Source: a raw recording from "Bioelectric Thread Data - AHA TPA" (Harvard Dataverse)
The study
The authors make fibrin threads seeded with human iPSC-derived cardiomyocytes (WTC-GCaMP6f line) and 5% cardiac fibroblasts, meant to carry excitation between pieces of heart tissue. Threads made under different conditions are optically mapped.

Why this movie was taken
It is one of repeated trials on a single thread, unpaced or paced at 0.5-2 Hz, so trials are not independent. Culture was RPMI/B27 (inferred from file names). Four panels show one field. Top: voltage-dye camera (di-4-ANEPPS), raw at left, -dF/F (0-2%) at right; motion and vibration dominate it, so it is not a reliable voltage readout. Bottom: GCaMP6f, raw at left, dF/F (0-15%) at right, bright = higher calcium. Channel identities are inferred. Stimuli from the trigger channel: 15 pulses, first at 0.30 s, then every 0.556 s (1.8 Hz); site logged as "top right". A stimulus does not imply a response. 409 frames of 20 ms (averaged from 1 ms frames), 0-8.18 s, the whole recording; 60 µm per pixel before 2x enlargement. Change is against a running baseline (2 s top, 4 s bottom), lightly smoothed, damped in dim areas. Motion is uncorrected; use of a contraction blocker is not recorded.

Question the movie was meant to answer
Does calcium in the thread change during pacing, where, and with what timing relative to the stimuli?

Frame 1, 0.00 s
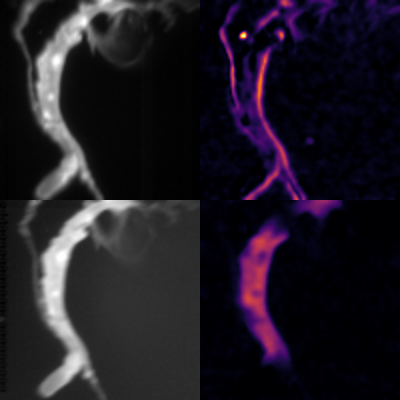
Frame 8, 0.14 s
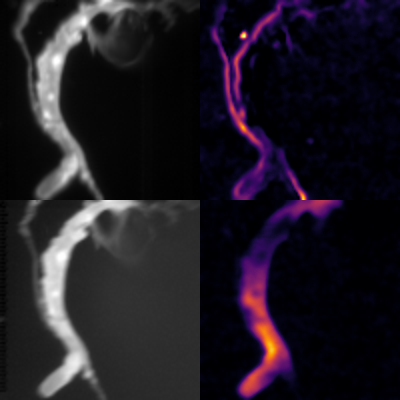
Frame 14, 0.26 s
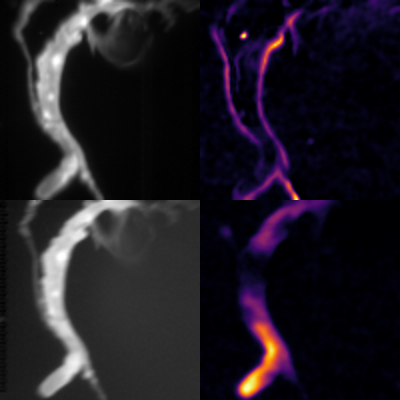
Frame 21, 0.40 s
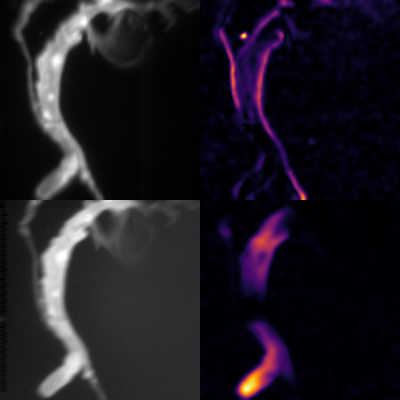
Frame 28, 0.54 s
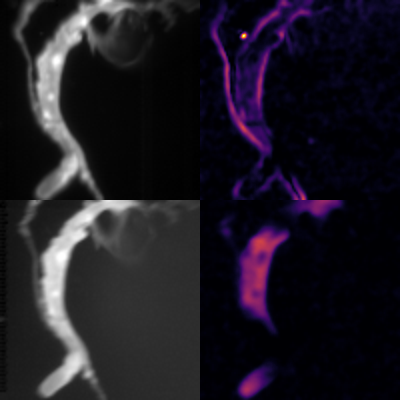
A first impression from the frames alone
One wave fails at the arch-shoulder junction, with a weak, short-lived transient just upstream. Seen: the response to the 0.30 s pulse fills the arch at 0.68 s, but only a faint streak remains mid-arch at 0.92 s and no new rise appears in the thick segment until the next wave. At a similar phase of conducted beats (3.17, 7.60 s) the lower arch and shoulder are still strongly elevated. Established: waves approaching a refractory or heavily loaded region can weaken before they stop. Inference: conduction was probably decremental over the last part of the arch rather than stopping abruptly. Later waves cross the same place without an obvious lasting delay, so the block was functional rather than a fixed gap.

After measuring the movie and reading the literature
Paced heart thread drops one beat where it widens
In a lab-made thread of human heart cells paced 1.8 times a second, one calcium wave crosses a narrow stretch, arrives sooner after the previous wave than any that got through, and stops near where the thread widens; a single beat is dropped at the same spot in two other recordings of this same thread.

The cause of this block is untested: there is no usable voltage signal, no premature-stimulus series and only one thread. What can be shown is where and when it happens.

The thread is paced at its top right, and calcium waves run down a narrow arch into a thicker segment. The first reader saw one wave fail where they meet and suspected it had faded gradually.

The failure is real. The response to the 0.30 s pulse passes 1.20 mm at 0.51 s and 1.68 mm at 0.57 s, and nothing rises beyond about 2.2 mm, across the whole visible width; the thick segment waits 0.98 s for its next beat. Averaging and display cannot remove a beat over 5 mm of thread.

The fading is only partly there. At the reader's comparison times the arch is no dimmer on the blocked beat up to 1.6 mm, and durations are normal to 1.7 mm. Upstroke speed is about 0.94 of steady beats to 1.3 mm, then 0.87-0.72 over 1.5-1.86 mm, more than the 2-4% beat-to-beat variation, before falling to zero within about 0.4 mm. In both repeats the weakening is flat along the arch, and the preceding, similarly weak beat conducted. So there is a modest weakening and then a nearly abrupt stop.

The block repeats in 2 of 2 other 1.8 Hz movies within 0.1 mm and in 0 of 2 slower ones. In those two, the thread first answers every second pulse, then every pulse. Two late-starting, slowing beats are followed by one that starts sooner, arrives early and fails; 1:1 then continues. The movie under test has matching far-end intervals (0.68 then 0.90 s, against 0.69 then 0.87 s), so it probably starts partway through the same change, though its earlier beat was less delayed.

Recovery time separates outcomes: 3 of 3 blocked waves arrive 0.33-0.35 s after the shoulder last fired, 47 of 47 conducted waves after at least 0.38 s. The separation holds in 49 of 52 measuring choices; only about 17 conducted waves come near the limit. Because the blocks also share a stage of the transition, this is correlation, not proof.

The site coincides with widening from 0.42 to 0.67 mm, low calcium signal and slow conduction. Slowness alone is not the answer, since a stretch at 4.8 mm is as slow or slower and never blocked. Load, coupling and refractoriness remain unseparated.

Rate-dependent block near a narrow-to-wide junction is already known in human stem-cell heart muscle (PMC6610482). This is a new case: one beat lost as 2:1 becomes 1:1 in a conducting thread with little timing reserve at 1.8 Hz.

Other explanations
1. Gradual decrement along the arch (first reader): not as sole account (about 15%). Part is real in 019: 13-28% weaker over 1.5-1.86 mm. In 020/021 the blocked beat is weak (0.7-0.8) but flat from 1.1 to 1.86 mm, and the preceding beat, equally weak at 1.14-1.32 mm (0.77-0.95), conducted. A short decremental zone at 1.7-2.2 mm cannot be told from blur.
2. Refractory patch without geometry: not excluded (about 35% as sole cause). Calcium duration at 1 Hz is flat across the site (0.63, 0.62, 0.63 s at 1.32, 2.04, 2.40 mm), but it is a poor proxy.
3. Poor coupling or sparse muscle at 1.7-2.1 mm: not excluded, compatible with the main reading. dF/F is low (5% against 19% at 2.64 mm) and conduction locally slow at 1 Hz.
4. First pulse premature on a slower native rhythm in 019: about 15%. Arch activity before 0.30 s is nearly in phase with the train (lag 0.01 s at 0.54 mm).
5. Classical Wenckebach at the junction alone: partly right. Delays lengthen before the drop, but latency also shortens suddenly, and steady 1:1 has equally long junction delay without block.
6. Calcium-release failure with voltage conducting: <10%, untestable without voltage.
7. Motion, display or averaging: excluded for the missing beat (raw traces, whole width, 3 movies); display range and running baseline probably made the arch look weak.

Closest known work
Nearest: PMC6610482 (opened), atrial-like hiPSC-cardiomyocyte monolayers with a narrow-to-wide pattern. Same: 1:1 at lower rates, then delay, intermittent regional block and 2:1 block near the transition; block close to the interface when fibroblasts are added; explained by source-sink mismatch plus dispersion of refractoriness. Differs: designed 2D pattern, mostly 5-7 Hz, voltage mapping. Left as new: one dropped beat at a natural widening in a 3D thread while 2:1 becomes 1:1 at constant 1.8 Hz, not described in the passages read. It cites Rohr and Kucera 1997, Kondratyev 2007, Auerbach 2011 (not opened).
PMC4935945 (opened): model of block at a heterogeneity with refractory period longer than the pacing period, called Wenckebach block. Differs: simulation; the block spreads, here it resolves after one beat.
PMC5874259 (abstract opening only): review of source-sink mismatch causing functional block.
PMC6004416, PMC10528042 (openings only): fibrin threads or fibres with stem-cell cardiomyocytes; about contraction and beating rate.

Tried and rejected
First path ran along the thread's edge near the top; re-centred. Premature first stimulus on a slower rhythm: weakened by template timing and by identical far-end intervals in 020/021. Longer calcium transients in the shoulder as cause: durations flat. "Slowest stretch of the thread" as the reason for the site: dropped, because 4.8 mm is as slow or slower without block. "Normal arch amplitude": narrowed, because the 13-28% weakening exceeds beat-to-beat variation. Upstroke ratios below about 1 mm in 020/021 (0.2-0.6) are low, probably slow capture upstrokes and the measuring window; not used. For 021 only one steady beat served as reference. Movie 001 (one event, misregistered at the top) not used; 000 not opened (limit of five); voltage panel not used. Whether 2:1 arises at the electrode or upstream of the view cannot be told.

